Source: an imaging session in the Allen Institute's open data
# A motor cortex neuron that won more often without clearly doing more

For nineteen minutes, one neuron near the top of a mouse's motor cortex controlled a water spout. When the cell brightened, the spout stepped towards the mouth. The mouse won 59% of its early trials and 86% of its later ones, which looks like the fast learning this task is known for.

The neuron itself tells a different story. It produced three or four bursts of activity a minute, early and late, much as it had at rest before the task. The bursts tended to come when the animal seemed to be moving, and the starting cue did not reliably trigger them. The clearest change halfway through the session was a small rise in the signal of every recorded cell at once, most likely from the microscope's electronics. That rise is large enough to explain the whole improvement.

The session is therefore a view of a cortical neuron whose own activity was only loosely connected to reward, and of a mouse that was paid well regardless.

## The circuit and the task

Neurons in layer 2/3 of motor cortex combine input from sensory cortex, from the thalamus and from one another, and many pass the result to the deeper neurons that project towards the brainstem and spinal cord. A brain-computer interface gives one of these cells, the conditioned neuron, an artificial output. The brain is not told which cell was chosen. It has to find out from the consequences of its own activity.

In other mice this takes minutes. Daie and colleagues (2026, bioRxiv preprint) found that the conditioned neuron's response grew 2.2-fold within 40 trials, while most surrounding neurons changed little. They also found altered connections among local neurons, especially those active before a trial began.

Here the animal was a head-fixed wild-type male, about twelve weeks old and a month past an injection into the cortex. The records name neither the calcium indicator nor the cell type, and do not say how much training came before. Eighteen hand-picked cells in primary motor cortex, 125 µm deep, were imaged about 19 times a second. Nearly four minutes of rest were followed by 119 complete trials.

Each trial began with a cue. The spout then had ten seconds to travel 6 mm, in 11 or 12 steps, after which a lick released water. The mouse won 88 trials. Brightness is given below in the microscope's own units. The conditioned neuron idled at about 22. The spout began to move at 36 and reached full speed at 48, and these settings never changed. Steps followed this cell's brightening by about 0.2 seconds, a lead that no other cell showed.

All the measurements below come from this one session.

## 1. The neuron's bursts were powerful, but supplied only a third of the steps

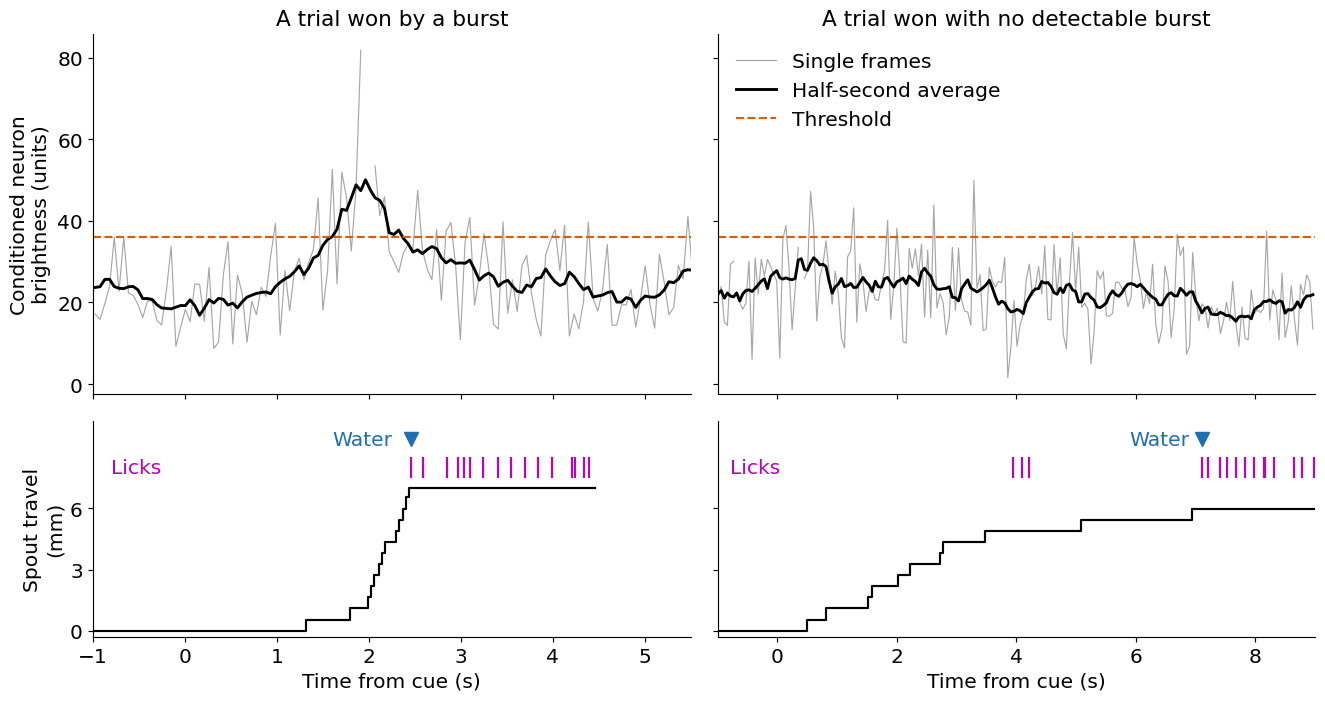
The conditioned neuron produced 66 clear bursts during the task, a burst being a half-second rise in calcium signal more than four times the noise. Its signal fell that far below baseline only four times. A typical burst lifted the cell 73% above baseline and lasted about 0.9 seconds, and the largest more than tripled its brightness. These events most likely reflect short runs of action potentials.

A burst drove the spout at 8.3 steps a second, against 1.3 at other times. Trials containing a burst were won 89% of the time, with a median winning time of 3.3 seconds. Trials without one were won 62% of the time, in 5.8 seconds. The cell's activity plainly mattered.

Yet bursts filled only 6% of trial time and supplied only 31% of the steps. Forty of the 88 wins contained no detectable burst at all. Though the brightest of the 18, the cell was dim, and its measured brightness jittered by about 8 units from one frame to the next, as expected when few photons are collected. The threshold stood less than two such jitters above baseline. Between bursts, 6 to 8% of frames crossed it, and since the spout never stepped backwards during a trial, these crossings added up.

Some small, real calcium events must be hidden in that jitter. But a calcium signal persists over several frames, and between bursts successive frames were almost unrelated (correlation 0.06). Most of what moved the spout in those stretches was measurement noise, which the brain could neither produce nor foresee.

## 2. Success rose with a shift that was shared by every cell

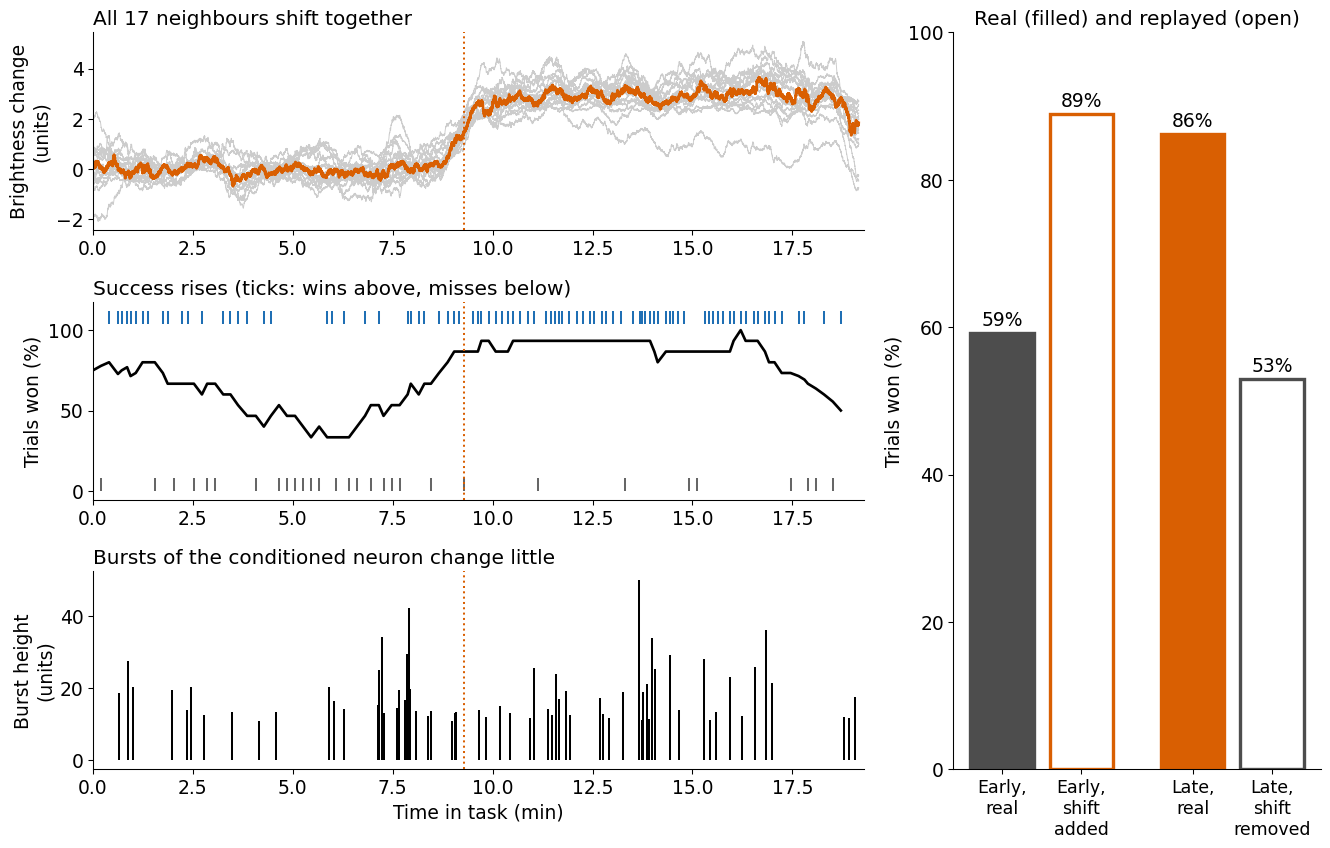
About nine minutes into the task, over roughly 40 seconds, all 17 neighbours brightened by an average of 2.9 units. They stayed there until almost the end. The mouse won 32 of 54 trials before the midpoint of this shift and 56 of 65 after it. Wins and misses came in long runs, so the timing alone could be coincidence.

A change of brain state could brighten a whole population, but two things argue against one. First, the rise was about the same in dim and bright cells, so that the dimmest doubled while the brightest neighbour gained a quarter. Second, it brought no extra noise. More light means more photon noise, and brighter cells were indeed noisier (correlation 0.94). A real gain of this size should have added 6 to 8 to each cell's frame-to-frame variance. The measured change was −0.5. The likeliest cause is a drift in the detector's electrical zero, although no dark measurement exists to confirm it.

Three units is little, but it is a fifth of the gap between the conditioned neuron's baseline and the threshold. When the neuron's early activity is replayed through an approximation of the spout's rule with the shift added, 16 of the 22 misses become wins, and early success reaches 89%. When its late activity is replayed with the shift removed, success falls to about 53%.

The cell's push on the spout, meaning its average signal above threshold, was 1.67 times as large late as early. Without the shift the ratio was 1.13, with a 95% interval of 0.82 to 1.58.

Some evidence leaves room for modest learning. The mouse won five of six trials shortly before the shift began, just after a cluster of large bursts. Apart from the shift, the neuron's baseline also faded, from about 23 to 21 units, which worked against the animal and may explain the slump in the first half. Measured against its own moving baseline, the cell pushed 1.31 times as hard late as early (interval 0.98 to 1.78). A real gain of that size cannot be excluded, but none is needed to account for the wins.

## 3. The neuron burst about as often at rest as for water

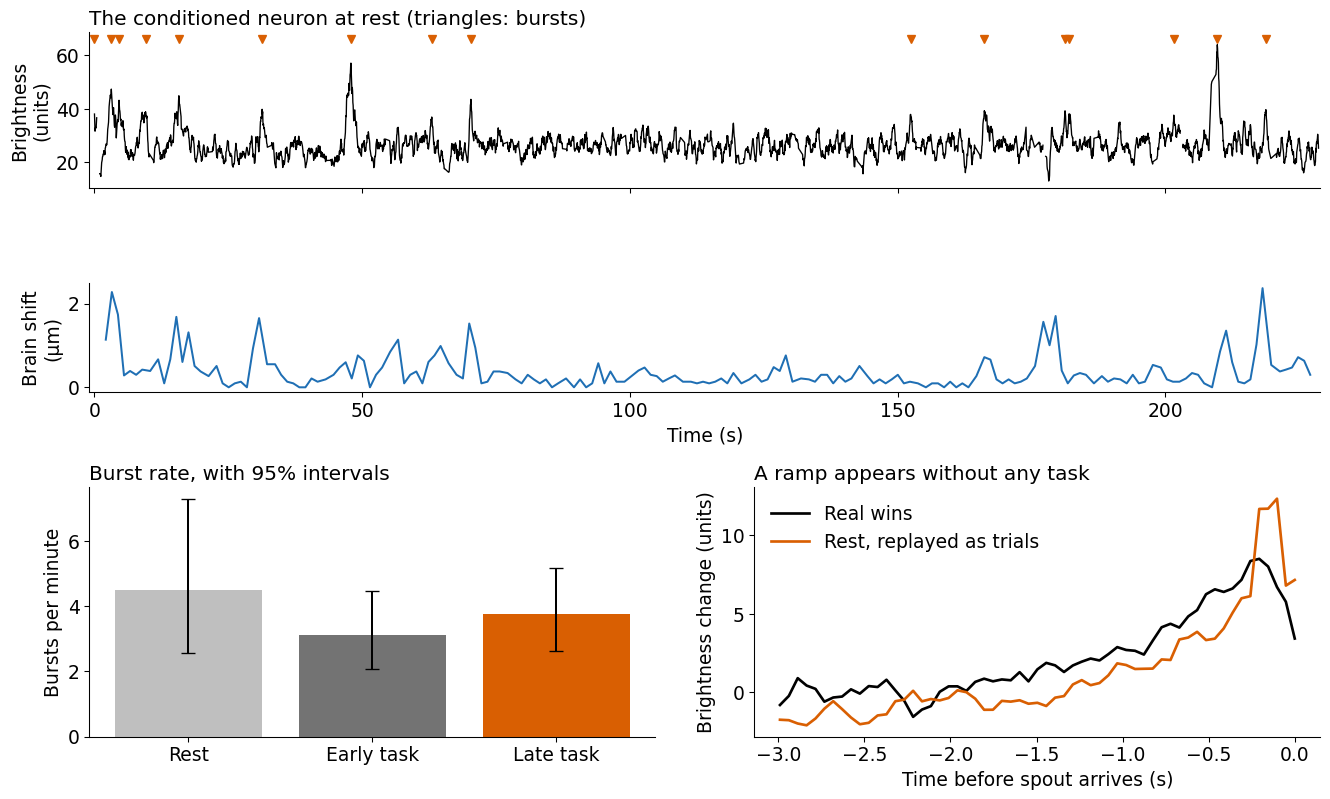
The conditioned neuron produced 4.5 bursts a minute at rest, 3.1 in the early task and 3.8 in the late task. The early-to-late difference was well within chance (p = 0.46), and stricter or looser definitions of a burst gave the same answer. Five of the 16 resting bursts came in the first 20 seconds of imaging, and without that stretch the resting rate was 3.4. Burst height was also steady, with medians of 13.5 units at rest, 15.4 early and 15.1 late.

A cell could serve the task by moving its bursts to the right moments without making more of them. There was little sign of this. Bursts began 3.6 times a minute while the spout was under the cell's control, and 4.7 times a minute in the pauses before trials. Those could still pay if they outlasted the pause: the three fastest wins, each taking about half a second, came from bursts already under way at the cue. Within trials the rate rose from 2.9 early to 4.3 late, but that rests on only 19 and 25 events. The cell was about 3% brighter than usual around the cue, but this rise began beforehand and came from a minority of trials. No cell responded reliably to the cue itself.

The cell did ramp up before each win, averaging 5.4 units above baseline in the last second. This resembles preparation for an action. However, a win is by definition the moment when the cell has just been bright. Its resting activity, replayed as if it were a series of trials, gives a ramp of the same average size, also 5.4 units. That resting activity would have won about 78% of trials under the early conditions, but only because its baseline was two units brighter. With baselines matched, it does no better than the early task.

The simplest reading is that the inputs which made this cell burst at rest went on doing so during the task, and the spout collected the results.

## 4. Bursts tended to come with signs of movement

What were those inputs? Small displacements of the brain give a clue, because the brain shifts when a head-fixed mouse moves its body or jaw.

At rest, the brain moved sideways by 0.85 µm between successive one-second readings around a burst, against 0.36 µm at random times (p < 0.001). The twofold difference held with the restless first 20 seconds left out. During the stillest stretch of rest, the neuron went about 80 seconds without a burst. The same link appeared in the task, at 0.65 against 0.44 µm, and it held for bursts far from any reward. The link was loose, however. One of the largest resting bursts came with little displacement, and most displacements above 1 µm came without a burst.

Movement can fake a burst by carrying a bright structure into focus, but that seems unlikely to be the main explanation. Bursts were almost all upward, and the largest movements made this cell go dark. Brain position and the signals of all the other cells together predicted only about 9% of burst height in held-out data.

The neuron is probably recruited by some movement or change of posture, through motor commands, sensory feedback or the arousal that comes with both. No pupil or body measurements were available to separate these. The movement does not seem to be licking. Only 5 bursts began while the mouse was collecting and drinking its water, where about 12 were expected (p = 0.015). That deficit is tentative, because drinking also moved the cell slightly out of focus.

## 5. The faint neighbours barely brightened with it

When the conditioned neuron burst, it rose by an average of 17.5 units. The other 17 cells rose by an average of 0.4, about 2% as much. Even that may not be neural, since each step of the spout motor briefly added about half a unit to the dimmest cells' signals.

Only one neighbour was frequently and clearly active, with 31 bursts. The others had between 0 and 14, where noise alone gives a few. The active neighbour also tended to burst around movement, and 6 of its 31 bursts fell within a second of one in the conditioned neuron. That is nearly twice the chance number, but too few to establish or exclude a link (p = 0.14). Pairs of cells were weakly correlated both in the task (median 0.06) and at rest (0.05), but the neighbours' signals were almost entirely noise, which would keep correlations low even between cells that fired together.

The bursts were thus not part of a large wave of excitation through the local tissue. This fits the usual picture of layer 2/3, where strong shared inhibition lets only a few cells fire at once. The selectivity was not evidence of skill, because the cell stood out just as much before it controlled anything. It may still have had weak partners among these cells, or strong ones among the many neurons not sampled.

## 6. Apparent reward responses followed the movement of the tissue

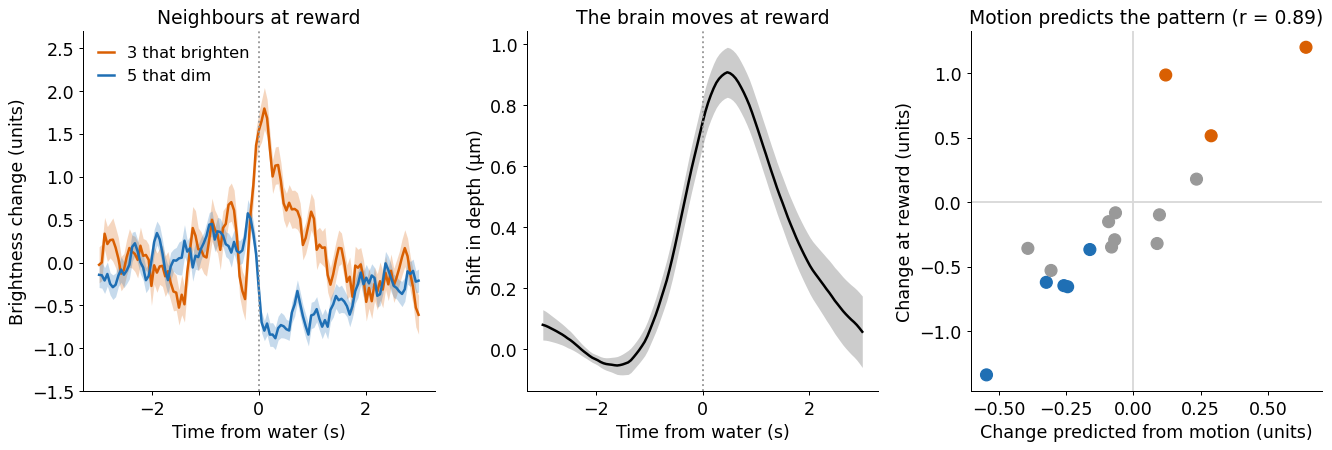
Eight of the 17 neighbours changed reliably in the second after water arrived. Three brightened and five dimmed, by 6 to 15%. The pattern across cells was highly repeatable between odd and even rewards (correlation 0.90). It would be natural to describe a reward-excited and a reward-inhibited population.

But the brain moved at about the same moment. It shifted in depth by about 0.85 µm, in the same direction on 77 of 88 rewards, presumably pushed by the jaw and tongue. A cell lying just off the focal plane brightens or dims with such a shift, depending on which side it lies. This is a known hazard of imaging awake animals (Ryan and colleagues, 2020, Journal of Physiology).

Each cell's sensitivity to displacement, measured at times far from any lick, predicted its reward response closely (correlation 0.89). Sensitivity measured at rest, before the task, did nearly as well (0.75). The actual changes were one and a half to two times the predicted size. The slow, smoothed motion readings blur the onset of the displacement and probably understate it, but some real activity may be mixed in. Motor cortex is known to contain neurons that fire with licking. These eight cells give no secure evidence of it.

## 7. The mouse followed the spout closely, whatever had moved it

The animal was engaged for nearly the whole session. Its tongue met the spout a median of 0.13 seconds after arrival, and within 0.3 seconds on 79 of 88 wins. The median is less than one cycle of its licking rhythm, which ran at about 7 licks a second. It was probably already reaching as the spout came in.

The delay was 0.13 seconds on wins with a burst and 0.14 seconds on wins without one. If the mouse had been issuing a deliberate command and anticipating its result, it might have been readier after a burst. It showed no such advantage, though licking this prompt leaves little room for one. The sound and touch of the approaching spout could explain its timing.

One behaviour did change. Up to trial 90, the mouse touched the spout before arrival on 40 of 65 wins. Afterwards it did so on only 3 of 23, while still collecting water in a median of 0.17 seconds. Near the end, two rewards drew only two licks each in the first second and a half, against a usual eleven. Fading thirst is the likeliest cause. If so, it removed the eager early licks first and the drinking itself later. Four of the last nine trials were missed, but that need not reflect thirst, because the neuron's baseline had by then sunk back to its early level.

## What the session suggests

The measured picture is of a sparsely active neuron in upper motor cortex that bursts a few times a minute, with little visible company among its sampled neighbours, and apparently more often when the animal moves. Making water depend on that neuron for 119 trials did not detectably change how often or how strongly it burst.

Why it changed so little is a guess. Reward is thought to strengthen the synapses that were active just before it arrived. For that to single out one neuron, reward must be considerably more likely after the neuron fires than after it stays quiet. Here, nearly half the wins came without a burst. After the shift, the mouse won every trial with a burst, but also 24 of 33 trials without one. A burst still saved it a couple of seconds, but many rewards would have reinforced whatever else the cortex happened to be doing.

One session cannot show that this weak dependence prevented learning. The mice of Daie and colleagues learned with the threshold at the cell's resting median, so a low threshold alone is no barrier. This cell may have been hard to recruit, or the mouse may have needed longer. The idea does make a prediction: if bursts rather than noise supplied most of the steps, the same neuron should come to burst more often, perhaps as the mouse repeated the movement that already seems to go with its bursts.

